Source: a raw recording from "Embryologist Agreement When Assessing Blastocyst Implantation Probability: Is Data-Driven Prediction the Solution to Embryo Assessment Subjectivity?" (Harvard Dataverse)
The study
The deposit holds 143 time-lapse recordings, each of one human IVF embryo. Its spreadsheets show that embryologists and a model graded the videos for implantation probability; three embryologists also gave morphology scores. There are no treatment or control groups.

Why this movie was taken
It is one recording of the collection, which was assembled to study how embryos are assessed; it was not chosen for what it shows and may be uneventful. One living embryo lies in a round microwell of a time-lapse incubator (EmbryoScope-type, inferred). Grey is label-free transmitted light at one focal plane; the large ring is the well wall. There are 478 frames, about 15 min apart, from 0.5 to 119.8 h on the instrument's clock (zero not stated; inferred insemination): frame 100 = 25.2 h, 200 = 50.3 h, 300 = 75.2 h, 400 = 100.2 h. No stimulus or treatment is recorded; insemination method, culture conditions and pixel size are unknown. Frames were resampled from 681, so a few repeat; the source's later part, with no embryo in view, was cut. Compressed video, shrunk to 360 px, corner labels blanked, no registration. Abrupt whole-field changes of position, focus or brightness are probably from the instrument or dish handling.
Question the movie can be used to answer: what visible changes does this embryo undergo over the recording, and when?

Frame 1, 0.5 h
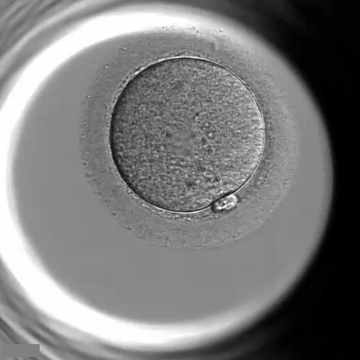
The system is a single human egg at the very start of development, a large cell stocked with maternal mRNA, proteins and mitochondria and enclosed by the zona pellucida, the glycoprotein coat that binds sperm and later holds the blastomeres together. In human embryos generally, sperm entry triggers calcium oscillations that release the egg from metaphase II arrest; it then extrudes a second polar body, forms two pronuclei, and cleaves without growth on maternal supplies until its own genome takes over around the four- to eight-cell stage, before compaction and blastocyst formation. No treatment is applied, so the recording asks which of these steps this embryo completes, and when.

At 0.5 h it is one uncleaved, round cell that nearly fills its zona, leaving little perivitelline space. One small, refractile body is lodged in that space and indents the egg surface. It is probably the first polar body, which would mean meiosis I is complete. No pronuclei are visible, as expected soon after insemination, so fertilization cannot yet be confirmed. The cytoplasm is finely and fairly evenly granular, with a smoother patch near the centre, perhaps a local thinning of organelles, and a few coarser inclusions toward the polar body. The contrast is refractive, so spindle and chromosomes stay unseen.

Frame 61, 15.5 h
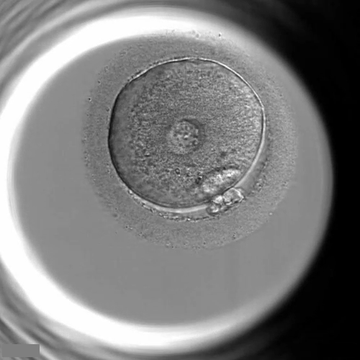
The egg has been activated and forms what are very probably two pronuclei. Between 3 and 5.5 h a second, elongated refractile body appears beside the first, where the egg surface is flattened. This is probably the second polar body leaving as meiosis II finishes, although fragmentation of the first is possible. From about 7 h this elongated body shortens, leaves the gap it lay in and overlaps the egg's edge, later shifting along it. It probably lies over or under the egg rather than inside it; second polar bodies of other human zygotes can move in an amoeboid way (PMC11989818).

A faint round nucleus emerges near the centre by 10.5 h, as a nuclear envelope re-forms around decondensing chromatin, and is sharply outlined at 15.5 h with several nucleolar precursor bodies inside. At 13.5 to 14 h a second round outline shows partly behind it, and by 15.5 h only its rim is exposed. Two overlapping pronuclei fit normal fertilization, one set from the egg and one from the sperm.

By about 12.5 h granules have withdrawn from much of the cortex, leaving a clear rim. In other human zygotes, microtubules gather organelles around the pronuclei, which probably explains this. The egg has also drawn away from the zona near the polar bodies, widening the perivitelline space.

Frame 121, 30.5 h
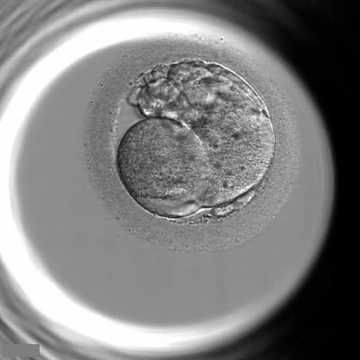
The zygote completes its pronuclear stage, enters its first mitosis, cleaves, and then fragments heavily within an hour. The two pronuclei, at first overlapping, are both fully outlined by 18 h, which supports normal two-pronuclear fertilization. They lie side by side at 20.5 h, with several nucleolar precursor bodies near their shared border. In other zygotes, microtubules and dynein bring pronuclei together, and chromatin gathers with these bodies at the interface.

Granules return gradually to the clear cortical rim between about 17.5 and 23.5 h. This happens while both pronuclei are still intact, so organelles spread outward before mitosis begins rather than because a spindle forms. Both pronuclei remain visible at 24.8 h and are gone at 25.3 h, as their envelopes break down. About 2.5 h later, between 27.5 and 27.8 h, a deep furrow separates two blastomeres; the line across one is probably their overlap.

Fragmentation follows at once. Small bodies line the furrow at 28 h, and by 28.3 to 29 h thin-walled blebs and irregular pieces crowd the cleft and bulge under the zona. Probably unstable cortex is pinching off cytoplasm. By 30.5 h the pieces are gathered in one membrane-bound cluster against the granular cell mass, while the neighbouring blastomere is smooth, so some were probably transient blebs that retracted and others are true fragments.

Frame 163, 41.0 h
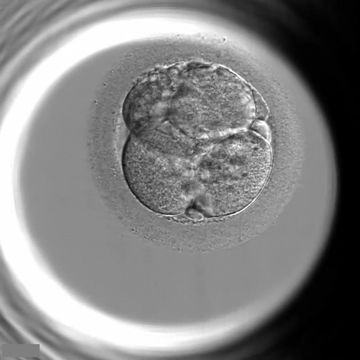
The embryo passes through a quiet two-cell interphase and then cleaves again, reaching about four blastomeres. From 32.3 to 37.5 h the two blastomeres flatten broadly against each other, as the cortical tension that rounds dividing cells probably relaxes. Several smooth, round patches appear near their border. Some may be nuclei, and more than one per cell would mean multinucleation, but overlapping fragments or vacuoles could look the same.

Almost all of the division falls between 38.3 and 39 h: the cells round up and deep clefts part them, with both blastomeres dividing within about half an hour of each other. This is about 11 h after the first cleavage, a plausible length for a human second cell cycle. By 41 h two blastomeres lie side by side near the probable polar bodies, with a large oval cell and a darker, partly hidden one opposite; overlap makes the exact count uncertain.

The fragment cluster lasts through interphase, so it was not just brief blebbing. By 41 h it is thinner, with small bodies along the zona and between cells; some were probably reabsorbed, others displaced out of focus.

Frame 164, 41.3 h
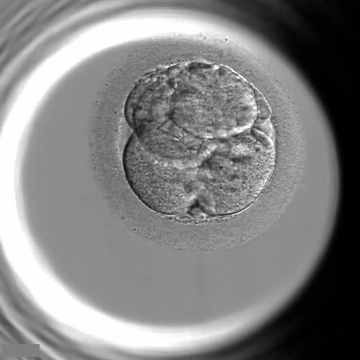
The embryo stays at about four blastomeres, with no new furrow in these 15 minutes, so the cells are probably settling after their second cleavage. The partly hidden blastomere now shows a clearer curved border crossing its neighbour. This strengthens the reading that it is a separate cell lying at another depth, and so the count of about four, though a small shift of the embryo or focus could also have revealed the edge.

The clearest local change is in the gap between the large oval blastomere and the neighbour below it. A smooth, rounded body there becomes a flatter, fainter wedge, and a lens-shaped outline appears on the neighbour's shoulder. A soft fragment is probably being squeezed as the cells adjust against the zona, but a bleb retracting or a body tilting out of focus would look similar. The probable polar body in the opposite cleft also becomes less distinct, which fits a slight change of position or focus.

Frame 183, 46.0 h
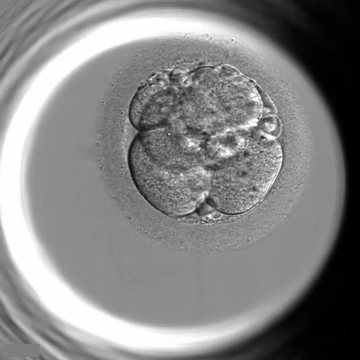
The embryo stays at about four blastomeres with no new furrow, so it is probably in its third interphase. In other human embryos, this stage often lasts many hours before the next divisions. The large oval blastomere loses its crisp lower and inner outline between 41.3 and 42.8 h, probably flattening against its neighbours as division-related cortical tension eases, although a tilt would also blur that border. No nucleus is distinct enough to confirm the phase.

Fragments rearrange meanwhile. The soft wedge between the oval cell and the neighbour below it begins rounding by 42.8 h and is a sharply outlined sphere by 44.5 h, persisting to 46 h. Its persistence favours a fragment over the retracting bleb considered earlier; freed from squeezing, membrane tension would round it up. Irregular refractile bodies also become prominent where the blastomeres meet centrally, and a rounded one emerges along the opposite upper margin. These could be displaced or rotated into focus rather than newly shed.

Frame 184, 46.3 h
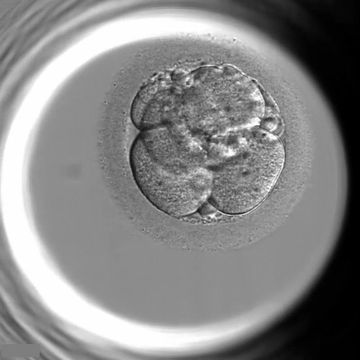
The embryo remains at about four blastomeres, with no new furrow and no cell rounding up for division, so this 15-minute step fits continued third interphase. A faint, smooth round area lies in the blastomere beside the cleft with the probable polar bodies, near that cell's inner border. It was already hinted at during the previous hour and is now slightly easier to follow. It could be an interphase nucleus, but it lacks a sharp envelope or distinct nucleolar bodies, and a vacuole or an overlapping fragment would look similar.

The fragment between the large oval cell and its neighbour keeps its rounded outline, and the central refractile bodies keep their arrangement. No fragment is being shed, squeezed flat or reabsorbed over this step. The whole well shifts slightly, so the displacement of the embryo is not cell movement. Such stillness is expected in a cell cycle that lasts many hours, with growth-free blastomeres replicating their DNA between divisions.

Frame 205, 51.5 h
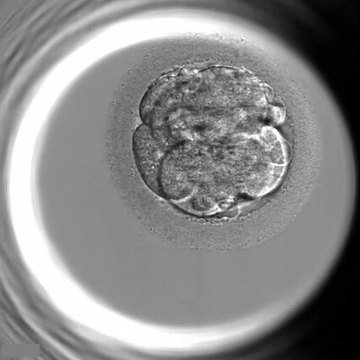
The embryo leaves its quiet four-cell interphase and probably begins third-cycle divisions. Its cell outlines change little until 49.3 h, and the round patch in the blastomere beside the probable polar bodies persists until then, favouring a nucleus. At 49.5 h the patch is lost, through either envelope breakdown or overlap.

In the single step between 49.3 and 49.5 h the two blastomeres flanking that cleft reshape abruptly: new curved borders cross them and a rounded cell lies over the former cleft. By 50.5 h the cell below the side fragment has puckered away from the zona, with another cell margin exposed beneath it. By 51.5 h this region has spread outward again, bearing thin-walled, clear bulges. Actomyosin contraction during cytokinesis, with membrane lifting off weak cortex as blebs, would explain this; some bulges may become fragments.

Tilting could expose some borders, but the side fragment stays roughly in place, which argues against simple rotation. At least one division is likely, nearly 11 h after the last, yet overlap prevents a reliable count.

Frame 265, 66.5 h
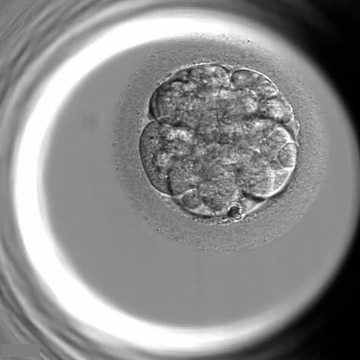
The embryo completes more of its third-cycle divisions, then settles into a slower, crowded stage of probably about eight cells, though overlap prevents a firm count. Partitioning comes in bursts. Between 52.8 and 53 h the broad upper mass splits, with a rounded cell and a new cleft at the top, and by 54 h the lower mass has also resolved into smaller blastomeres. Between 58 and 58.3 h the upper cells shift again and a straight border comes to bisect the rounded central cell, lasting for hours. This may be a late third-cycle division, although fainter lines crossed that cell earlier and tilt could have sharpened one. Blastomeres dividing hours apart are common in other human embryos at this stage.

The gap beneath the zona at the top gains small rounded bodies by 59 h, and by 61.5 h cells and fragments fill it, probably as blastomeres rearrange and spread. Internal borders then become harder to follow, yet deep clefts still scallop the outline. Flattening and overlap explain this better than compaction, in which E-cadherin adhesion and cortical contractility would smooth the surface.

The thin-walled compartments at the side persist for 15 h, favouring stable fragments over transient blebs. A clear body against the lower zona rounds up and becomes compact and dark by 66.5 h, probably a degenerating fragment or polar body.

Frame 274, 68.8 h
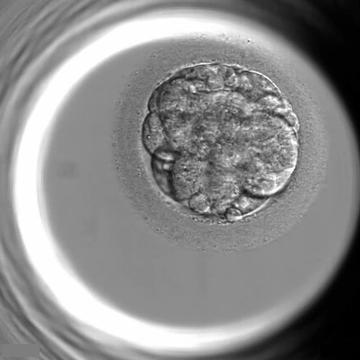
After a nearly static period until about 67.5 h, the embryo reorganises abruptly, probably as one or more blastomeres begin fourth-cycle divisions, although early compaction could contribute. The smooth outer cell lateral to the main mass still bulges against the zona at 68 h. By 68.5 h its margin has broken into a smaller upper lobe, a rounded body and a clear space or thin compartment below. By 68.8 h the body is flattened into a refractile lens at a deep indentation. Cortical actomyosin contraction during cytokinesis would explain this speed, but a collapsing fragment is possible and no separate daughters are clear.

The upper cleft becomes shallower while a curved border emerges beneath the top cells, probably as they spread or overlap. The thin walls of the opposite compartments fade between 68.5 and 68.8 h; resorption, rupture or rotation could explain that. The lower-zona body turns paler and rounder, so its earlier darkness was weak evidence of degeneration.

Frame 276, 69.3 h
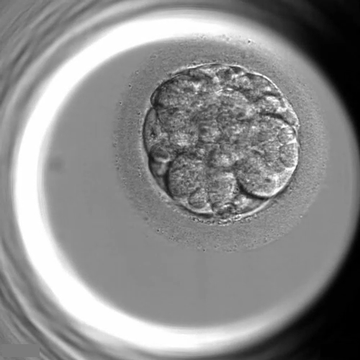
The embryo keeps remodelling, probably through continuing fourth-cycle divisions, with its cells now more separately outlined rather than smoothing together. This weakens the idea that early compaction drives the activity. Between 68.8 and 69.3 h the upper lateral blastomere becomes more rounded and the notch below it deepens, while the two lower blastomeres bulge as distinct, granular domes. Increased cortical tension around division would round cells this way. Several smaller contours also emerge centrally, but no furrow can be followed to a pair of daughters, so the count stays uncertain.

The refractile lens at the lateral indentation fills out into a darker, rounded body by 69 h and persists, arguing against irreversible collapse. Thin-walled compartments on the opposite side are visible again, making the earlier suggestion of resorption or rupture unlikely; they were probably tilted or out of focus. The lower-zona body darkens and loses its round outline, perhaps through squeezing. A slight focal change could account for some of these differences.

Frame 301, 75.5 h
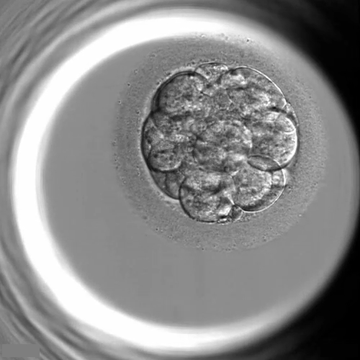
The embryo very probably completes at least one fourth-cycle division and remains an uncompacted, fragmented cluster. The fast phase falls between 69.8 and 70.3 h. First a lower cell bulges out against the zona and curved borders appear in the region of the refractile body. Then, between 70 and 70.3 h, a deep cleft cuts into the large lateral blastomere on the side with the thin-walled compartments, leaving two granular domes and an empty wedge beneath the zona. This is the clearest candidate yet for a furrow with two daughters, although separation of overlapping cells remains possible. An actomyosin ring would produce such a rapid inward cut. On the opposite side, the refractile-body region gives way to a rounded, granular cell by 71.3 h.

The lower probable daughter is rounded at 71.3 h, but by 72.5 h a clear, thin-walled crescent lies outside its granular core. The crescent enlarges and then overlaps the upper daughter in a lens-shaped area by 75.5 h. Its persistence favours a stable bulge or adjoining fragment over a brief bleb.

By 75.5 h a rounded central cell and a smooth dome beneath the upper zona are also distinct, through mitotic rounding, rearrangement or altered depth. Sharp clefts argue against established compaction.

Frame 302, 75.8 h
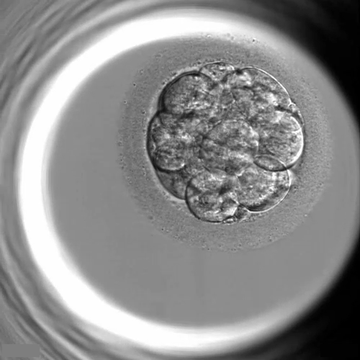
The embryo remains an uncompacted cluster, with no new furrow and no separation of daughters in this 15-minute step. The well and embryo shift together, so that displacement is not cell movement. Relative to its neighbours, the rounded central cell keeps its place and outline, and deep clefts still separate the outer blastomeres, so adhesion has not yet smoothed the surface.

The two probable daughters still overlap in the same lens-shaped area, which fits a stable contact between cells lying at different depths. The lower one's clear crescent is less sharply divided from its granular core, perhaps because cytoplasm is spreading back into a bulge, though a slight focal change could blur that boundary. In the neighbouring lower dome, a small rounded contour becomes clearer beside the cleft while the body against the zona looks flatter. Soft fragments are probably being squeezed there, but tilt would look similar, and one step cannot establish a new bleb or fragment.

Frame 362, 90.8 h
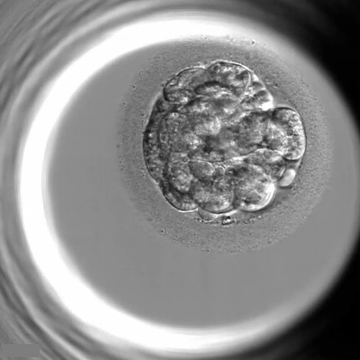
The embryo compacts partially, then loosens abruptly. From 78 to 80.8 h the protruding lower dome draws in, leaving small bodies against the zona, and the lateral cells' borders begin to fade. By 83.3 to 85.8 h one side and the centre form a broad granular mass with a smooth outer contour. Probably E-cadherin contacts are spreading and actomyosin tension is pulling cells together, as in other human morulae. Small cells or fragments stay separate around the opposite margin and below, so compaction is incomplete; loss of focus could exaggerate the fading.

At 88.3 h a rounded cell stands out beside bright and dark patches, perhaps a small gap between cells. By 90.8 h the mass has opened into distinct lobes, with a deep notch, a long internal boundary and space beneath the zona beside a clear round body. Partial decompaction, probably with cell division and cortical contraction, fits best. Collapse of an early cavity is possible, but no clear blastocoel preceded it.

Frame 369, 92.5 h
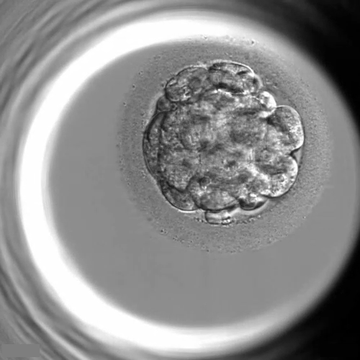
The embryo reverses much of its loosening within about 1.5 h and begins to compact again, with some cells still outside the main mass. The fast phase comes first: from 90.8 to 91.5 h the long internal boundary breaks up and disappears, the lower lobe beside the notch shrinks, and a granular dome takes the place of the clear round body, meeting the lateral cell at a sharp cleft. Cytokinesis or a cell pushing outward could produce this, but no furrow can be followed to two daughters, and rotation may contribute.

From 92 to 92.5 h the change slows and borders in the centre fade into a broad granular mass, probably as adhesion is restored and cortical tension draws cells inward. The upper cells stay behind a distinct curved border, with a refractile body at its end, so they are probably excluded from compaction, as happens to some cells and fragments in other human morulae. A small ring-like body, perhaps a vacuole or trapped fragment, persists inside. No blastocoel is visible.

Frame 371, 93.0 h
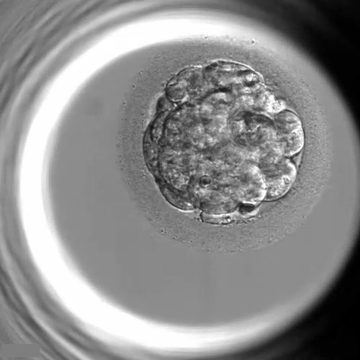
The embryo's renewed compaction is interrupted, as individual borders re-emerge inside the mass. Little changes until 92.8 h, but by 93 h a large granular cell beside the ring-like body bulges out with a smooth, rounded edge, overlapping the neighbouring lateral dome. The small body below that cell becomes compact and dark against the zona, probably squeezed. A curved boundary also appears deep to the upper lateral cell, with irregular dark and bright patches beneath it.

Renewed cortical tension in a cell entering or leaving division could round it up and locally loosen its contacts, but no furrow or daughter pair is visible. The curved boundary could be a cell edge or a small gap; it is too little to call a blastocoel. The refractile body at the end of the upper border flattens into a granular area, so the upper cells look less sharply separated there. The ring-like body is crisper, suggesting some focal change, but the altered outer contours indicate real rearrangement too.

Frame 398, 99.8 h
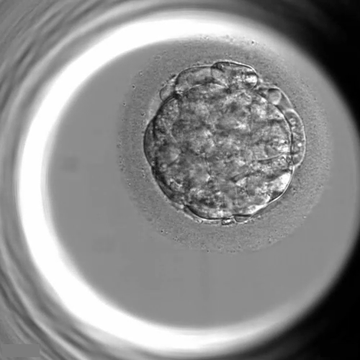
The embryo now compacts in earnest, becoming a morula with some cells and fragments left outside. The fast phase falls between 94 and 95.3 h, when the lateral domes and deep clefts give way to a nearly continuous contour. By 96.5 to 98.5 h a smooth, round mass has a sharp boundary and few visible internal borders. Spreading E-cadherin contacts and cortical actomyosin tension probably pull the cells together, as in other morulae. The bulging at 93 h was therefore only a brief interruption.

Material left outside includes the upper cells, a clear rounded body and a granular crescent against the lateral zona, supporting the earlier reading of exclusion.

By 99.8 h the mass presses closer to the lower zona, flattening the bodies there, and a cobbled pattern with fine lines appears near its lateral edge. Outer cells may be flattening into an epithelium, with early fluid uptake, but refocusing could reveal such borders and no distinct blastocoel is visible.

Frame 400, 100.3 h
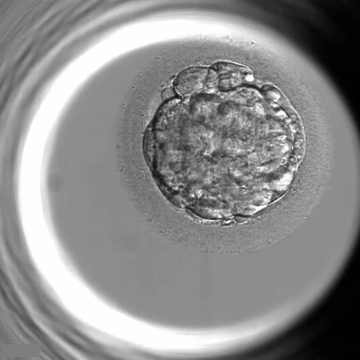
The morula keeps reshaping as a compacted mass and separates more clearly from the upper cells it has left out. Most of the change comes by 100 h: the mass gains a crisp, dark upper border, and one excluded cell becomes a distinct oval while its neighbour shows a small, partitioned body inside or overlapping it. Cortical tension along the outer surface of the mass, with little adhesion to these cells, would probably sharpen that border.

On the lateral side, the mass edges outward, narrowing the granular crescent against the zona and flattening the clear round body. The mass may be starting to swell with fluid, or simply shifting within the zona.

Rounded, darker contours also appear just beneath the upper border by 100.3 h, while the cobbled pattern fades; radial lines persist laterally. These could be cell borders or folds at another depth, so epithelial flattening remains unproven, and no blastocoel is distinct.

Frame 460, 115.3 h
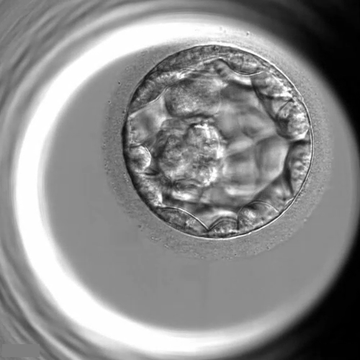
The morula becomes an expanding blastocyst. Cell borders sharpen by 101.8 to 102.8 h, and angular clear gaps separate many cells at 104.5 to 105.3 h. Rather than failed compaction, this is probably fluid opening spaces inside. By 105.8 to 106.3 h the gaps on one side have merged into a clear cavity between inner cells and a row of plump outer cells, an early blastocoel. As in other mammalian blastocysts, outer trophectoderm cells probably pump sodium inward, with water following while tight junctions retain it.

Fluid at first fills space already enclosed, for the diameter rises by only about 2% by 107.5 h. Then swelling speeds up. By 115.3 h the embryo is about 20% wider and its zona roughly a fifth thinner, as pressure stretches both. Outer cells spread into a scalloped ring, while pale polygons across the cavity are probably trophectoderm out of focus. Loosely grouped, rounded inner cells gather into a granular mound, the probable inner cell mass.

The previously excluded upper cells flatten into a crescent beneath the zona. They may remain excluded, pressed outward, though some could have joined the trophectoderm. No hatching is visible.

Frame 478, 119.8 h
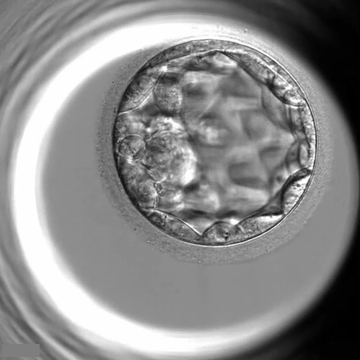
The blastocyst pauses in its swelling, shrinks slightly, then expands beyond its earlier size. Swelling continues to 116 h, then the diameter falls by about 6%, roughly a sixth of the volume, mostly between 116.3 and 116.5 h. Outer cells look plumper as tension falls, yet the wall stays mostly against the zona. Just before this, a cell in the wall opposite the inner cells rounds up into a smooth sphere, from 115.8 h, and it is losing that shape by 116.8 h. It is probably entering mitosis, which might have loosened its junctions, but no daughters are seen and one coincidence cannot establish the cause. Why human blastocysts collapse remains unclear; failing pumps or junctions are proposed (PMC10546075), as is contraction of the layer.

Recovery is slower, regaining the lost size by about 118.5 h and ending about 6% wider than at 115.3 h, so the epithelium probably resealed and kept pumping. Outer cells stretch into longer, thinner segments by 119.8 h, especially along the upper lateral wall, and the zona thins further, unbroken.

The probable inner cell mass draws closer to one wall, where rounded and polygonal cell outlines become clearer, through adhesion and pressure from the cavity or a change in depth. A smooth dome above it persists until 119.5 h, then is lost at 119.8 h, leaving a smaller granular cell; retraction, flattening or tilt could explain this. The recording ends with an expanded, unhatched blastocyst.

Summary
A fertilized human egg first divides without growing, on maternal stores. Its cells then adhere and seal into an epithelium that, in other mammals, pumps fluid inward to form a blastocoel. This embryo probably released its second polar body by 5.5 h. Two overlapping pronuclei were first seen at 13.5 to 14 h and were distinct by 18 h. Their envelopes broke down between 24.8 and 25.3 h, the egg cleaved between 27.5 and 27.8 h, and it fragmented heavily by 28 to 29 h. It reached about four cells by 39 h and probably about eight by 66.5 h, after third-cycle divisions starting near 49.5 h. Further divisions probably occurred around 68 to 71 h. The cells partly compacted by 83 to 86 h, loosened by 90.8 h, and compacted firmly between 94 and 98.5 h, leaving some cells and fragments outside. Fluid spaces appeared by 104.5 to 105.3 h and a one-sided cavity by about 106 h; rapid swelling began after 107.5 h. The blastocyst briefly shrank at 116 to 116.8 h, re-expanded, and ended at 119.8 h with a thinned, unbroken zona and a probable inner cell mass.

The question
The movie answers the question clearly for the main stages and partly for the details. The embryo is one cell at 0.5 h, clearly two-pronuclear from 18 to 24.8 h, two-celled from 27.8 h, about four cells from 39 to 49.3 h, a multicellular, fragmented cluster by 69.3 h, compacted by 96.5 to 98.5 h, and a blastocyst with a small cavity from about 106 h, expanded at 119.8 h. The single focal plane leaves cell counts beyond four, individual later divisions and fragment fates uncertain, because cells overlap and tilt. Lineage identities rest on position and shape, without markers. One untreated embryo shows its own sequence, but neither the causes of these changes nor its implantation potential.

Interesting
1. Compaction was reversible. The mass loosened at 88 to 90.8 h, began closing again by 92.5 h, and bulged at 93 h before compacting firmly. Mitotic rounding may transiently weaken contacts. The reversal is fairly certain, its cause is not. Imaging E-cadherin, myosin and chromosomes live in donated research embryos would test whether divisions precede loosening.

2. Upper cells stayed outside the morula through 100.3 h, then flattened into a crescent beneath the zona. Exclusion might remove abnormal cells, or they might later rejoin the trophectoderm. Initial exclusion is likely, but their fate is unknown. Optical sectioning, lineage labelling and single-cell chromosome analysis could distinguish these.

3. The blastocyst lost about 6% of its diameter between 116 and 116.8 h and regained it by about 118.5 h. A cell in its wall had rounded up, probably for mitosis, just before the shrinkage. Leakage past that cell, leakage elsewhere or trophectoderm contraction could explain the loss. The volume change is fairly certain, the mechanism unknown. Tracking a fluid tracer, junction proteins, chromosomes and myosin, with pump or myosin inhibition, would separate leakage, contraction and refilling.

